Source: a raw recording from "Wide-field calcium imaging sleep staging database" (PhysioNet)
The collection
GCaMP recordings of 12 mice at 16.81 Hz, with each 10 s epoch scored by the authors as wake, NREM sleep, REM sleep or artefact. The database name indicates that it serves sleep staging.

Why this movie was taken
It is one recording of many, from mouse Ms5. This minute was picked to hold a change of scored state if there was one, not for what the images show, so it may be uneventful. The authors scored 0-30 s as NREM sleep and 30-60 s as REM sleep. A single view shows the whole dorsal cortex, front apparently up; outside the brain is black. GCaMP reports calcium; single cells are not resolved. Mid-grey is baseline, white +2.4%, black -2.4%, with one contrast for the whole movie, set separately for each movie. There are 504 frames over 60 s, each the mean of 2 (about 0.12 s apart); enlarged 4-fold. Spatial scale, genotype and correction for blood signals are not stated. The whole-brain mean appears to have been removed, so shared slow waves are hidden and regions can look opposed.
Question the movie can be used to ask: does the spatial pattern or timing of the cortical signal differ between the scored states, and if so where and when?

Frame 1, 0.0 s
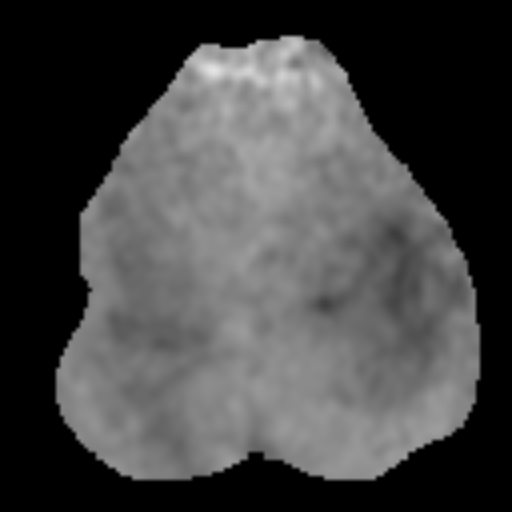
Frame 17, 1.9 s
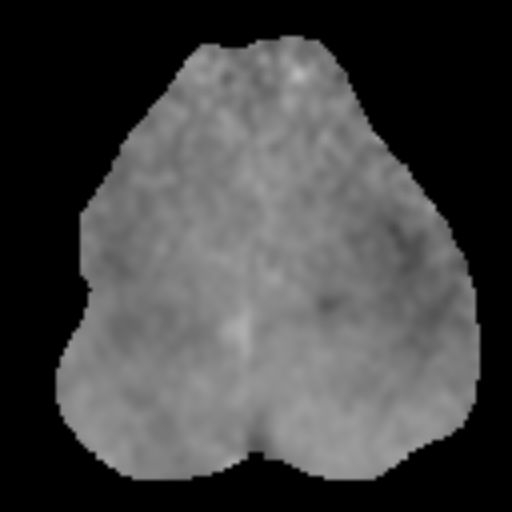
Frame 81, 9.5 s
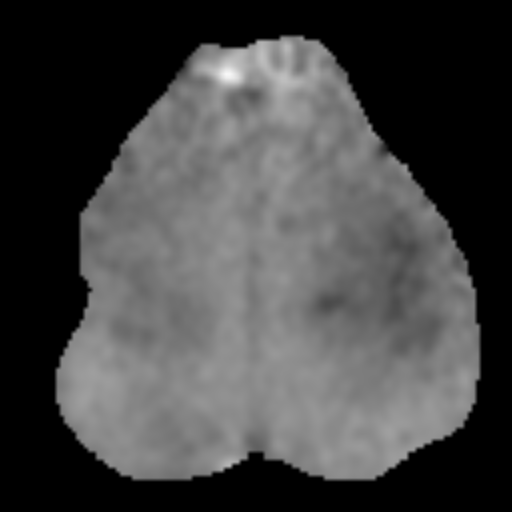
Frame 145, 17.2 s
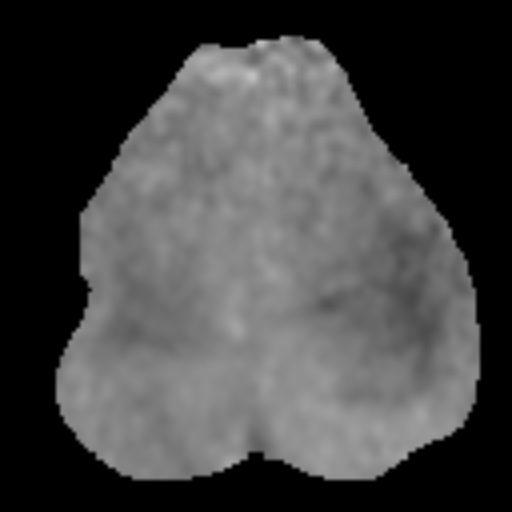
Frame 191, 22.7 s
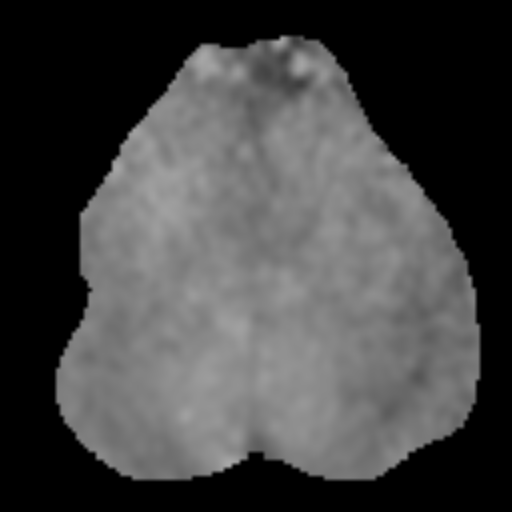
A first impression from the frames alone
The NREM somatosensory low appears to contain the surface-vessel lines that sharpen at the end of REM. At 58.1-59.9 s fine dark branching lines stand out: a transverse line toward the midline in one parietal cortex, a spot with a lateral branch in the opposite medial somatosensory cortex, and a short streak behind it. The first two sit where dark features already appear inside the low at 0.0, 5.1 and 20.5 s, and all three can be seen at 32.2-32.4 s. The notes treat the early patch as perhaps a vessel and the late lines as vessels. They do not use the match to reread the NREM low. Inference: at least part of the lopsided low is haemoglobin absorption organised around surface vessels, so a classifier trained on such maps could use blood as a sleep cue. The broad shading between the lines could still be neural.

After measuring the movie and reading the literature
Vessel-like lines barely shape a sleeping cortex's dim patch
In one sleeping mouse's brain movie, fine dark lines that look like surface blood vessels lie inside the dim patch seen in non-REM sleep, but they account for only a few per cent of its darkness, and whether diffuse blood causes the rest could not be tested.

What could not be tested comes first. No raw fluorescence or reflectance image was available, so calling the lines vessels is inference, and whether blood or calcium makes the broad low is open.

In this one Ms5 movie, a slow dim patch covers lateral somatosensory and parietal cortex in NREM, deeper at image right. The first reader matched thin late-REM lines to marks inside it and suggested that part of the patch is blood. The match holds for two of three marks. The medial spot is darker than its surround in 249 of 252 NREM frames and the opposite transverse line in 252 of 252; both stand out from windows elsewhere (ranks 0.001 and 0.007). The posterior streak is weak in NREM (rank 0.11), and the lateral part of the transverse line does not sharpen late (rank 0.22). Fine structure overall matches between NREM and late REM at r=0.32, beyond shifted controls.

The lines are probably vessels. They are fixed and branching; NREM lines recur in 2 of 3 other Ms5 recordings and late lines in only 1 of 3. In fc12 the lines turn from bright to dark.

They do not make the low. At image right the depth is 0.652% on the late lines and 0.658% off them. Over 18 choices of side and threshold the lines add -1% to 7%, and filling narrow lines leaves 95-98% of the depth in 12 of 12 five-second bins. A synthetic low built only from these lines, even with 3-pixel halos, would have given at least 40% and at most 78%. Against this, the left low is deeper on its lines (0.548 against 0.349%), and a deliberately harsh mask leaves about 80%, so up to a fifth could be line-linked. Wider halos and capillary blood are untested. The low moves with the spot in NREM (r=0.64) at almost no lag, which fits shared blood signals, but also fixed dilution over vessels or regional calcium after mean removal.

A sleep-state cue is not supported. The spot is dark in 3 of 3 NREM epochs here but near zero in most of the 7 in two other recordings; it is dark in 6 of 6 REM epochs, from only two recordings. No classifier was tested.

The nearest opened paper masks vessels before mapping sleep states; related work corrects for haemoglobin, shows occlusion with GFP and documents vascular change in sleep. The source paper was not found. What is left is a small one-movie estimate.

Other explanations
(a) The low is mainly absorption along resolvable vessels: about 5%. Against: off-line depth, filling, and the synthetic control. (b) Diffuse parenchymal blood or imperfect haemoglobin correction makes the broad low: about 35%, untested. For: 94% of power below 0.3 Hz, and it moves with the spot (r=0.64) and left line (0.65) in NREM at about one frame's lag. Against: the spot link falls to r=0.24 over the whole minute. (c) Regional calcium relative to the brain mean: about 45%, untested; the slow spectrum gives it no positive support. (d) Mean removal itself making or deepening a regional low: about 20%, could add to b or c. (e) Lines as fixed dilution of fluorescence over vessels rather than dilation: as likely as a blood-volume change; sign reversal in fc12 fits it. (f) Motion: the spot's single-sign trough argues against, but late-line projection follows the sinus signal at r=0.89, so movement or a large vascular event may sharpen the late lines. (g) Lines as a sleep-state cue: not supported over 24 Ms5 epochs, though dark in 6 of 6 REM epochs, from two recordings only; no classifier was tested.

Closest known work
Nearest: PMC9653484 (passages opened), widefield calcium imaging over wake, NREM and REM with global signal removal. It masks surface vessels before making state maps, so this confound is already recognised in this use. It differs in reporting more somatosensory activation in NREM, and in the passages read does not give an on/off-vessel depth. PMC5648115 (passages opened): Thy1-GCaMP6 at 16.8 Hz with 523 nm ratiometric correction and global signal regression, possible overcorrection noted; not sleep, and its use for the present data is inference. PMC12119086 (passages opened): GFP controls show spatially uneven haemodynamic occlusion, not sleep. PMC7758068 (passages opened) and PMC9941497 (passages opened): large blood-volume and arteriole changes over NREM and REM, not GCaMP maps. Left as new: only the estimate, for one movie, that vessel-like lines supply a few per cent of a NREM low.

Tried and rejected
Late lines against the image-right low, fine contrast: not beyond chance at 6% (p=0.57) or 12% (p=0.07) masks, p=0.002 at 20%; left p<0.01 at all three. Main-movie first component against fc8: 0.17, at its null limit. Local NREM correlations with fc6 REM are negative for the streak (-0.55) and lateral region (-0.37), about zero for the left line (-0.10). Lag as a blood marker: uninformative. Fast power as a neural marker: 2% at 1-4.2 Hz, not decisive after mean removal. NREM state rule for the spot: rejected. Processing: mean removal, smoothing, 2-frame averaging and the chosen minute could create or deepen the broad low and set the sign of the lines, but a spatially uniform subtraction cannot draw fixed thin lines by itself. My high-pass filter can add bright flanks, but the troughs are present in unfiltered means. Time-averaging is not the cause, since the marks are dark in nearly all single frames. Not opened: Ms2, Ms4, Ms9.

